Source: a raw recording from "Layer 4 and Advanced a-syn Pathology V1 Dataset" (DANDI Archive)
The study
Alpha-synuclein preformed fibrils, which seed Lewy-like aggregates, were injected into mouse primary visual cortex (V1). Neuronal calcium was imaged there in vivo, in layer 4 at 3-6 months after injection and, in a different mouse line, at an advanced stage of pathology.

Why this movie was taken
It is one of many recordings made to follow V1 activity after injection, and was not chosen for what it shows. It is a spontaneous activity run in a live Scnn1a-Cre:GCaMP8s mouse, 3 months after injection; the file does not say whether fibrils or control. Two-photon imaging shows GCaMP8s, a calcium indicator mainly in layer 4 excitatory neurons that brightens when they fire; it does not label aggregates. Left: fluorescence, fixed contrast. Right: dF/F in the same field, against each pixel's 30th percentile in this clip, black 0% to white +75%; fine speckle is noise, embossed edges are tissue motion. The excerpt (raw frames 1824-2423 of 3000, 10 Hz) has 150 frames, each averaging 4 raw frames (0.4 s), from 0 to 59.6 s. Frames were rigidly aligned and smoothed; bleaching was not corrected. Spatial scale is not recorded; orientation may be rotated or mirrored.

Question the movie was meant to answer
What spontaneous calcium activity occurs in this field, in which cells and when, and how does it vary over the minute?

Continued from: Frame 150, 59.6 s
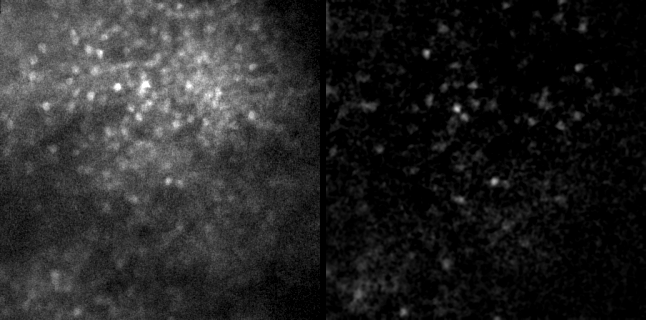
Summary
Layer 4 excitatory neurons in V1 receive thalamic input and excite one another. Spikes admit calcium, GCaMP8s brightens, and clearance dims it again. Over this minute, small, scattered sets of neurons were active at any moment and replaced one another over seconds. About ten stood out at 0 s. New sets followed the trough at 4.8 s, built up gradually from 12 to 15.6 s, and formed a loose central group at 27–28 s. A compact central neuron was active in that group and intermittently until about 35 s, then again from 43.2 to about 58 s, with varying strength; its upper neighbour brightened as it faded by 59.6 s.

A shared background signal also rose and fell, peaking at about 25% at 2.0–2.4 and 23.2 s, with its deepest troughs at 20.0, 36.8, 44.8 and 56.0 s and a slow recovery from 38 to 42.4 s. Common thalamic or recurrent drive, perhaps with arousal, is a likely source, since neuropil in mouse V1 fluctuates coherently over at least 200 µm (PMC5519560, layer 2/3). Labelled cells mostly kept their positions and sharpness through these swings, and their fine detail changed less than half as much as the diffuse signal, so neither focus nor a uniform brightness change readily explains most of them. Clear tissue movement was brief, at 34.4 s, with slighter shifts near 30 s. Some neurons brightened against the falling background, so their activity is more secure.

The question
The movie answers this partly. Spontaneous activity was sparse and distributed, mostly in the densely labelled band, with fewer active somata in the dim region, where weak expression or depth could hide others. Individual neurons showed brief transients (6.8–7.6 s), gradual build-ups (12–15.6 s) or prolonged elevation (43.2–58 s). Typical peak events took about 1.4 s to halve, against a median of 0.14 s for jGCaMP8s in V1 after visual stimulation (PMC10060165), so most probably reflect repeated firing that tapers off. I saw no event recruiting most somata together. Frames at 0, 8.8, 30.4, 50.4 and 59.6 s show the changing sets; 43.6 and 58.0 s show neurons active despite a falling background. The movie does not settle how much of the shared signal is neural, give spike rates or confirm each cell's identity. Three other spontaneous recordings, one from another mouse, show background swings of similar size, but without treatment labels none is a control and nothing follows about a fibril effect.

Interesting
First, certain neurons recur. The isolated soma below the band was active for about the first 9 s, mostly silent until 27 s, active again to about 33 s, and once more from 56.8 s to the end. The central neuron and the soma just above it also returned. They may belong to a more excitable or strongly driven subset. I am moderately confident; tracking them across the full recording and later sessions, with motion-corrected, neuropil-subtracted traces, would test this.

Second, several band somata look bright in raw fluorescence most of the time, the brightest at the display's ceiling in half or more of the frames, but rarely stand out in dF/F. One of them was nevertheless the most active cell at 15.6 s and below its baseline at 46–52 s, so brightness does not mean inactivity. They could be tonically active, have high resting calcium or simply express more indicator; the within-clip baseline would hide the first two. The pattern is fairly clear, its cause unknown. Targeted electrical recording, a calcium-independent co-label and later aggregate staining could separate these.

Third, firing in individual neurons appears largely separable from the shared signal: with surrounding neuropil subtracted, the typical active cell followed the background only weakly (correlation about 0.1), although the average over cells followed it more closely (about 0.7). That could mean local or cell-specific input beneath arousal-linked drive. My confidence is moderate at best, because subtraction is imperfect. Simultaneous pupil and locomotion tracking, a structural reference channel and imaging of thalamic axons would test it.

